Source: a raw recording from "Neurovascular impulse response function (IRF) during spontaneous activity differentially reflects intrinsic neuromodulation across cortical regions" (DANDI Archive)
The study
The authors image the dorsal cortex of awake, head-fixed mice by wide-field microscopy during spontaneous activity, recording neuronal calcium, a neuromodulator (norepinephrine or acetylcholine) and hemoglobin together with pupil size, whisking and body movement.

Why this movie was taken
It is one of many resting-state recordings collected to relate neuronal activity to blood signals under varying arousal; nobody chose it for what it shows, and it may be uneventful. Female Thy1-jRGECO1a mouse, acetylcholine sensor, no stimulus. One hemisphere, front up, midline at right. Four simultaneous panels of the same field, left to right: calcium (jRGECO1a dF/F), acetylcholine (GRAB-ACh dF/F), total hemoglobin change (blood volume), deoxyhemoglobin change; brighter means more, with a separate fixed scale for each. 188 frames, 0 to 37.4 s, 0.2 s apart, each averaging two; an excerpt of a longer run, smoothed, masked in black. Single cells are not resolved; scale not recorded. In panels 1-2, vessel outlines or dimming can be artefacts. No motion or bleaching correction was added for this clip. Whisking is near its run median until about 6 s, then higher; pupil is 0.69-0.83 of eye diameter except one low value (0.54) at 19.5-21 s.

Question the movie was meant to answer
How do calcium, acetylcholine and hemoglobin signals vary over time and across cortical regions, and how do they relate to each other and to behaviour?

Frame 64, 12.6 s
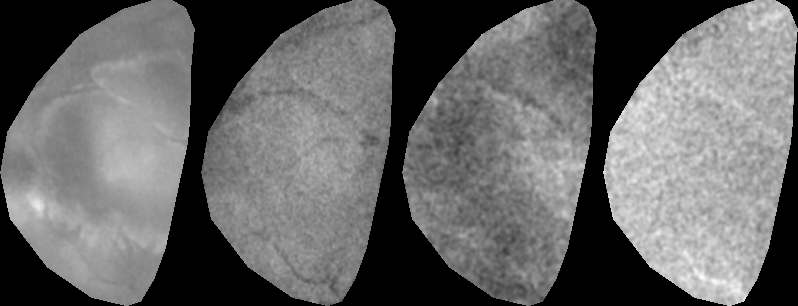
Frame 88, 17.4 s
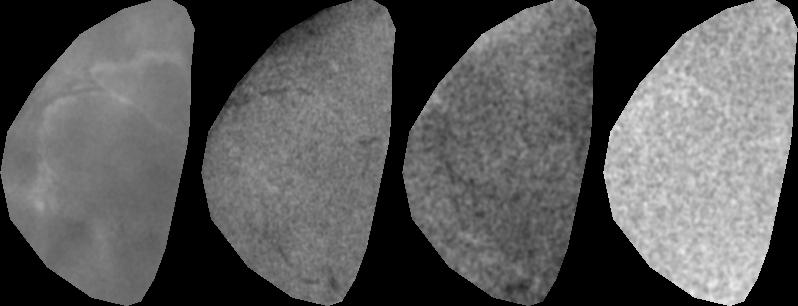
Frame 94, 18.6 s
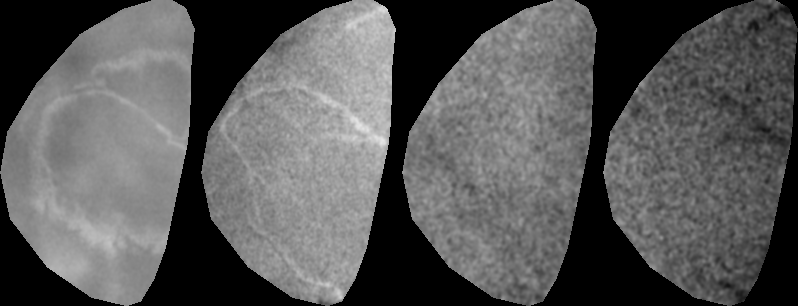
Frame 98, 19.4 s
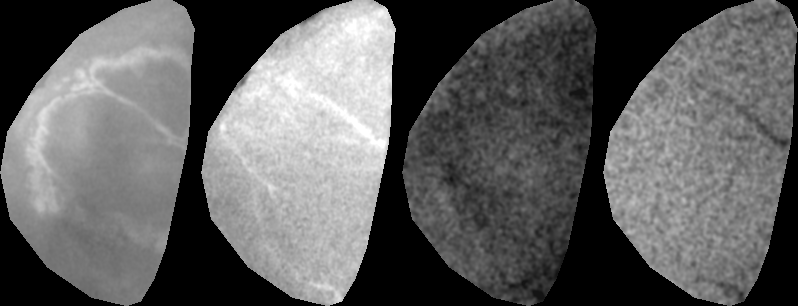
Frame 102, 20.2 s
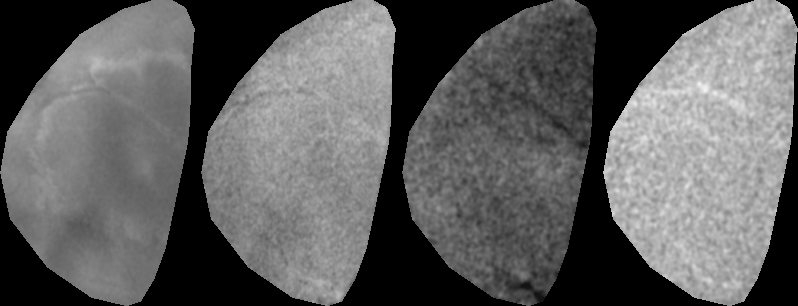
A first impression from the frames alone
Acetylcholine opposes blood volume globally but often not within the local medial patch. When blood leaves frontomedial cortex (19.4, 24.0 to 24.4 s) GRAB-ACh is brightest there, and when the posterolateral territory fills (25.6 to 26.2 s) GRAB-ACh is dark there. Yet when medial cortex has a strong local blood excess (12.6 to 12.8, 27.6 to 28.8, 34.0 to 35.2 s), GRAB-ACh shows no matching medial hole, including at 27.6 to 28.8 s when medial calcium is mostly low and red-sensor crosstalk should be small. Pure hemoglobin absorption should darken the medial patch as much as any other filled area. Inference: part of the hemisphere-wide opposition is real, so acetylcholine or a linked arousal signal accompanies vessel narrowing. At 36.2 s GRAB-ACh is darker over better-filled cortex, so the evidence is mixed and absorption must contribute.

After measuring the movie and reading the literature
Acetylcholine signal mirrors blood volume, possibly mostly optically
In both recordings of one of five mice, the weak acetylcholine-sensor signal usually goes down when blood volume goes up, less strongly for a blood patch near the midline, but most of it can be rebuilt from blood and calcium signals recorded at the same instant, so these clips cannot show that acetylcholine accompanies vessel narrowing.

The test that would decide this, an acetylcholine-insensitive sensor or an uncorrected channel, is not available, so the cause stays untested. The question is whether acetylcholine really rises as blood leaves cortex, given that the sensor does not darken over a local pool of blood near the midline.

The pattern is partly there. Sensor and blood volume oppose each other across the hemisphere (r -0.60; -0.91 with calcium removed and blood 0.2 s later). The sensor is above its median at 7 of 8 blood troughs and below it at 6 of 8 peaks. In the medial patch, blood exceeds the rest by 0.5-0.95 uM in the three windows named, yet the sensor differs by only +0.35, -0.04 and +0.13%; at 36 s it is darker by 0.71%. Opposition there is weaker, not missing: local slope -1.03 against -2.16 %/uM. It is shallower in 3 of 6 regions, similar in 2 and steeper in 1.

The opposition belongs to one mouse. Its other run repeats it; 0 of 4 movies from other mice have such a slope, and there 7 of 19 troughs and 6 of 19 peaks go the expected way.

The reader assumed uncorrected absorption. Pixel noise shared positively between sensor and hemoglobin maps in 6 of 6 movies suggests a correction was already applied, so we see its residue plus any leakage and real signal. In 4 of 4 weak-signal movies a zero-lag sum of total hemoglobin, deoxyhemoglobin and calcium explains 73-93% of the trace, beats shifted nulls and holds across halves. Weights transfer between the two runs of this mouse (84%) but fail in the other two weak-signal mice. A calcium weight of about 0.2, global and local, hides part of the patch's dip; whether that is leakage or physiology is unresolved.

Several results speak against a purely optical reading. The blood-volume weight is too large and too mouse-specific for ordinary under-correction, one coefficient fails across regions, and the sensor follows the pupil (r 0.57). An artery test first looked optical, but control positions gave similar weights. Against biology, the lag is nearly zero and blood volume follows neither pupil nor whisking.

The nearest opened paper, PMC12119086, shows that blood mimics weak GRAB signals with regional variation. The source paper could not be read; its record describes norepinephrine-associated vasoconstriction. Verdict: pattern partly real in one mouse, correction residue the likeliest cause (about 0.6), biology undecided.

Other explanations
1. Real arousal-linked opposition: ACh, or norepinephrine moving with it, rises as vessels narrow (about 0.30 for a substantial part). For: slope too steep for ordinary absorption and specific to one mouse; regional differences; ACh correlates with pupil (r 0.57); pupil is large for nearly all the clip; HbT is slightly later. Against: lag only 0-0.2 s, where a slower vessel response is expected (general knowledge); HbT tracks neither pupil (0.10) nor whisking (0.25); the part of ACh not explained by blood and calcium tracks neither (-0.14, -0.16), though this is weak, since regressing out blood would also remove real blood-linked ACh. Thy1_211 shows Ca-removed ACh ahead of lower HbT by 1.4 s (r -0.74): one clip only.
2. One uncorrected absorption coefficient: not supported (correction fingerprint; unequal slopes).
3. Common brightness change of illumination or motion: unlikely (inference). 1% at 525 nm equals several uM HbT, the wrong ratio. Motion was not measured.
4. Medial exception is only Ca leakage: partial. Slope goes from -0.31 to about -1, not to -2.
5. Medial exception is slow drift: partial. Residual drifts +0.04 %/s, high-passed local slope still -1.28.

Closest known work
Nearest: PMC12119086 (opened passages). Inert GFP shows hemodynamic signals comparable with GRAB sensors, varying by area and depth; GRAB-ACh3.0 exceeded GFP threefold at locomotion onset but resembled GFP for gratings. Same: weak GRAB signals mimicked by blood, region-dependent. Differs: no simultaneous HbT regression after model-based correction and no global/local split in the passages read. Left as new: only a mouse-specific residual slope of about -2 %/uM that is shallower in some regions, in two runs of one mouse.
PMC11177117 (opened passages): same sensor pair and hemoglobin channels, model-based correction of the green channel, red-to-green crosstalk judged small there. Differs: no residual opposition reported in the passages read.
PMC11209646 (opened passages): arousal and hemodynamics; slight negative frontal correlation attributed possibly to norepinephrine vasoconstriction. No acetylcholine sensor.
PMC10238096 (not opened, seen): cholinergic and noradrenergic axons track arousal; a lead for rival 1.

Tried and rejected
Raw ACh-HbT correlation alone (misleading; Ca and HbR must be included). Artery-minus-flank regression (R2 0.84) looked like optical evidence, but shifted controls gave similar coefficients, so it is withdrawn as evidence; event contrast was only HbT +0.11 uM. Vessel-scale HbT coefficients turn positive because noise is shared through the correction, so they do not measure absorption. Lag scan: 0-0.2 s, does not exclude biology. Strong-signal mice cannot test the local effect: signals of 7-11% swamp it (patch-scale slopes -10.3 and -0.8). Event counts without detrending mix slow changes with events.
COULD THE PROCESSING CAUSE IT? Yes, in part: the ACh panel is a processed channel whose correction uses the same hemoglobin estimates (inferred), so any correction error appears as an ACh-HbT relation. Averaging two 10 Hz frames limits lag resolution to 0.2 s; smoothing alone cannot create a hemisphere-wide opposition; the excerpt comes from the half of the run with most pupil variation, so it need not represent the run. 37 s clips make bootstrap intervals optimistic.

